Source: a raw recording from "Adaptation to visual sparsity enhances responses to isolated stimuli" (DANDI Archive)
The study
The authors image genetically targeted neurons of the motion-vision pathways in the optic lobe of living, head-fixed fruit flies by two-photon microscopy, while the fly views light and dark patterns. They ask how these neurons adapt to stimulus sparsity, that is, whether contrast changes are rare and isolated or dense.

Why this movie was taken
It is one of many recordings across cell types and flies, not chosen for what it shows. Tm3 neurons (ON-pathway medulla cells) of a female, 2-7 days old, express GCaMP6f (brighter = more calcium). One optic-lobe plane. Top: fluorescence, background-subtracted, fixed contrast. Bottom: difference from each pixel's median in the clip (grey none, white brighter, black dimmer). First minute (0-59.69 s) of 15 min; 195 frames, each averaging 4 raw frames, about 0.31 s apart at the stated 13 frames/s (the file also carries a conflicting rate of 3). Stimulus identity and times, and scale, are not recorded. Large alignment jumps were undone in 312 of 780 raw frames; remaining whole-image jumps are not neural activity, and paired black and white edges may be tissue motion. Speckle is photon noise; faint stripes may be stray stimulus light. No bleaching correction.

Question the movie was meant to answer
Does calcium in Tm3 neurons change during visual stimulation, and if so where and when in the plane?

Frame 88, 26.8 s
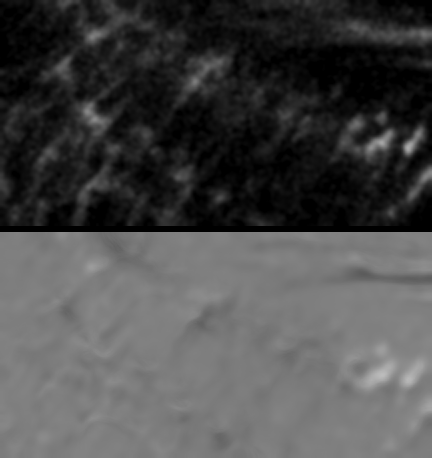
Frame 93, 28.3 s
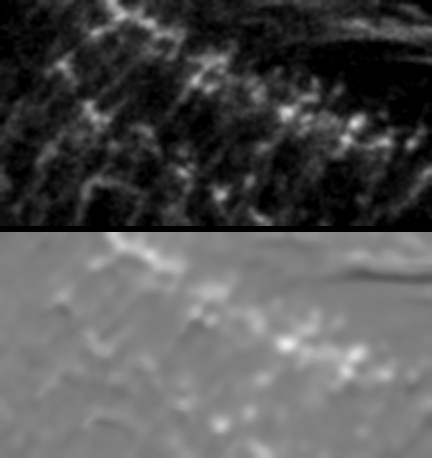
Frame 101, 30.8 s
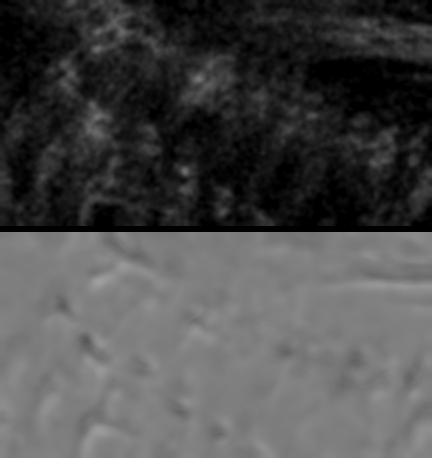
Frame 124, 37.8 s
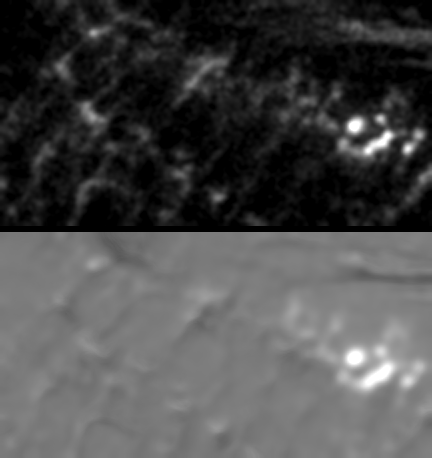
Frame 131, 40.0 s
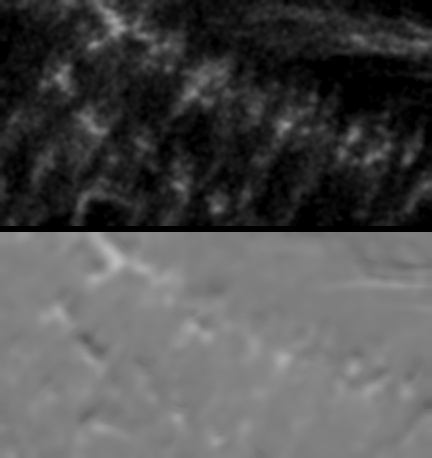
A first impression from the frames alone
Faint slow passes of Tm3 calcium that may precede each strong sweep and run in the same direction. Seen: the quiet spells are not silent. At 23.7 s the round profile leads and by 26.8 s the right-hand compact profile and edge pair lead, before the first strong sweep toward the edge column. At 32.0-34.5 s weak signal goes from the edge pair to the middle branches, before an outward sweep. At 42.2-44.3 s it goes from the round profile to a distant branch, before the second outward sweep. At 49-52 s it goes from the middle branches to the round profile and edge pair, before a sweep toward the edge. Each faint order matches the direction of the next strong sweep and takes about 2-3 s rather than 1-1.5 s. Inference: each trial might hold two passes in one direction, such as a dark edge or low-contrast pattern that drives this ON cell weakly, then a light edge. A weak Tm3 response to the non-preferred edge, or after it, would bear on ON-pathway rectification. Limits: only four cases, faint signal, displaced tissue in three of them, and the rise in the middle branches near 54.2 s does not fit.

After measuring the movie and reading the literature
Faint Tm3 activity between sweeps; order mostly unproven
Between strong travelling calcium responses these fly visual neurons show real but weak activity, yet it runs the same way as the next strong response in only two of four cases that hold up, too few to establish a rule.

The decisive tests, lags over all 15 minutes and comparison with the stimulus log, could not be run. In this minute, 2 of 4 quiet spells robustly match the direction of the next sweep, and the combined strict test is not significant (p=0.093).

Tm3 cells are columnar, so a moving edge should activate the chain in order. All 4 strong sweeps do so, with lags of +1.2, -0.6, -0.6 and +1.2 s across the chain after registration; 3 of 4 also pass the strict null.

The faint activity is real: quiet peaks usually exceed frame noise several-fold while landmarks stay nearly flat, and two local sequences are visible by eye. Its order is less secure. Without removing signal shared along the chain, no spell reaches p<0.05 for direction. With it removed, spells 1 and 4 match the next sweep, survive window changes and the loss of any profile, and hold within a single tissue position. Spell 2 has the right sign only if frames before a tissue jump are included; within one position it reverses. Spell 3 fails as a whole, although its last 2.5 s match in just 8 frames. A no-claim window also scored positive, and the middle profiles' rise at 54.2 s is out of order. Power was moderate, so weak order could be missed.

Could processing have made this? Averaging four raw frames gives 0.31 s sampling, too short to create 2-3 s lags, but it blends positions at jumps, and alignment undoing covers 312 raw frames. Right-hand profiles are dimmer when displaced. This plausibly affects spell 2, not the order within spells 1 and 4. The median-difference panel was not used. One plane and one minute were sampled, so out-of-plane motion and selection of windows remain possible.

One other Tm3 fly has a weak phase before the strong one in 3 of 4 trials, and a Mi1 fly shows two-phase responses, which favours a two-part stimulus. Both are quiet during this movie's spell 2, and no ordered precursor is shown in any of 4 other movies.

Inference: weak, probably stimulus-linked responses with partial order. Cause and mechanism are untested. The source abstract already reports positive responses of ON-pathway neurons to dark sparse stimuli, so the proposed biology would not be new; that label applies to the biology, not to the unproven order. The nearest paper opened, PMC10673857, images Tm3 but does not show this in the passages read. The source paper's Methods and figures were unavailable.

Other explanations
1. Spontaneous or shared fluctuations (state, movement, stray light, sweep decay) that look ordered in four hand-picked windows: about 35%. For: combined p=0.093; no stable order in spells 2 and 3; positive score in a no-claim window; silence at 32-35.5 s in two flies. Against: spells 1 and 4 hold under single-position and leave-one-out checks, with visible local sequences.
2. Displacement or focus change as the whole cause: about 12%. For: right-hand profiles are 0.51-0.73 as bright when displaced; spell 2's leading edge-pair peak is frame 105, the last before a jump, and its order reverses without the frames before it. So spell 2's reported start is not safe. Against: spells 1 and 4 lie within one position each.
3. The first reader's claim in full, a pass in the next sweep's direction before each sweep: about 8%. For: spells 1 and 4, and part of 3. Against: spell 2 on restriction, spell 3 overall, no shown repeat in 4 other movies.

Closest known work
Nearest paper opened: PMC10673857 (passages), calcium imaging of Tm3, Mi1 and other T4 inputs to expanding UV discs on green. Same cell type; no faint ordered pass before a response in the passages read.
Nearest overall: the source abstract via the record (no PMC id found). Same cells and data; positive responses of ON-pathway neurons to dark sparse stimuli; no mention of ordered passes before sweeps.
PMC5737883 (opened, passages): cites recordings in which Mi1 and Tm3 keep a DC component of 10-20% of the transient peak; not travelling.
PMC13211874 (opened, passages): C2/C3 cells answer ON, not OFF, edges but have a delayed OFF filter component; other cells.
PMC8967382 (opened, passages): L1 and L3 feed both pathways; not Tm3 edge responses.
PMC5582866 (opened, passages), PMC7485980 (opened, passages): background. PMC6884396 (opened): no match for Tm3 or Mi1.
Left as new if true: only a direction-matched, moving weak pass in Tm3 before each strong sweep, which is not established here.

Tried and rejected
Uncorrected frames (large jumps). Profile-shuffle test with shared signal left in: none of 4 spells reaches p<0.05 for direction. Dense 28-bin kymographs in 9 groups: zero slope in spells 1, 2 and 4, -2.4 s in spell 3 (p=0.055 for order), but they include non-responding tissue near the bend. Right-hand profiles only: direction p 0.22, 0.08, 1.0, 0.05. Shuffle p values after shared-signal removal are optimistic because neighbours share signal; the stricter shift null was added, which is itself conservative. Direction tests in other flies: most strong responses give zero slope, so their null is uninformative; a few weak windows in the Mi1 movie rec_16123727 gave p 0.005-0.02 with mixed slopes, not interpretable without its stimulus. NOT RUN: the remaining 14 min, raw 13 Hz frames and stimulus log were not available, and these are the decisive tests.

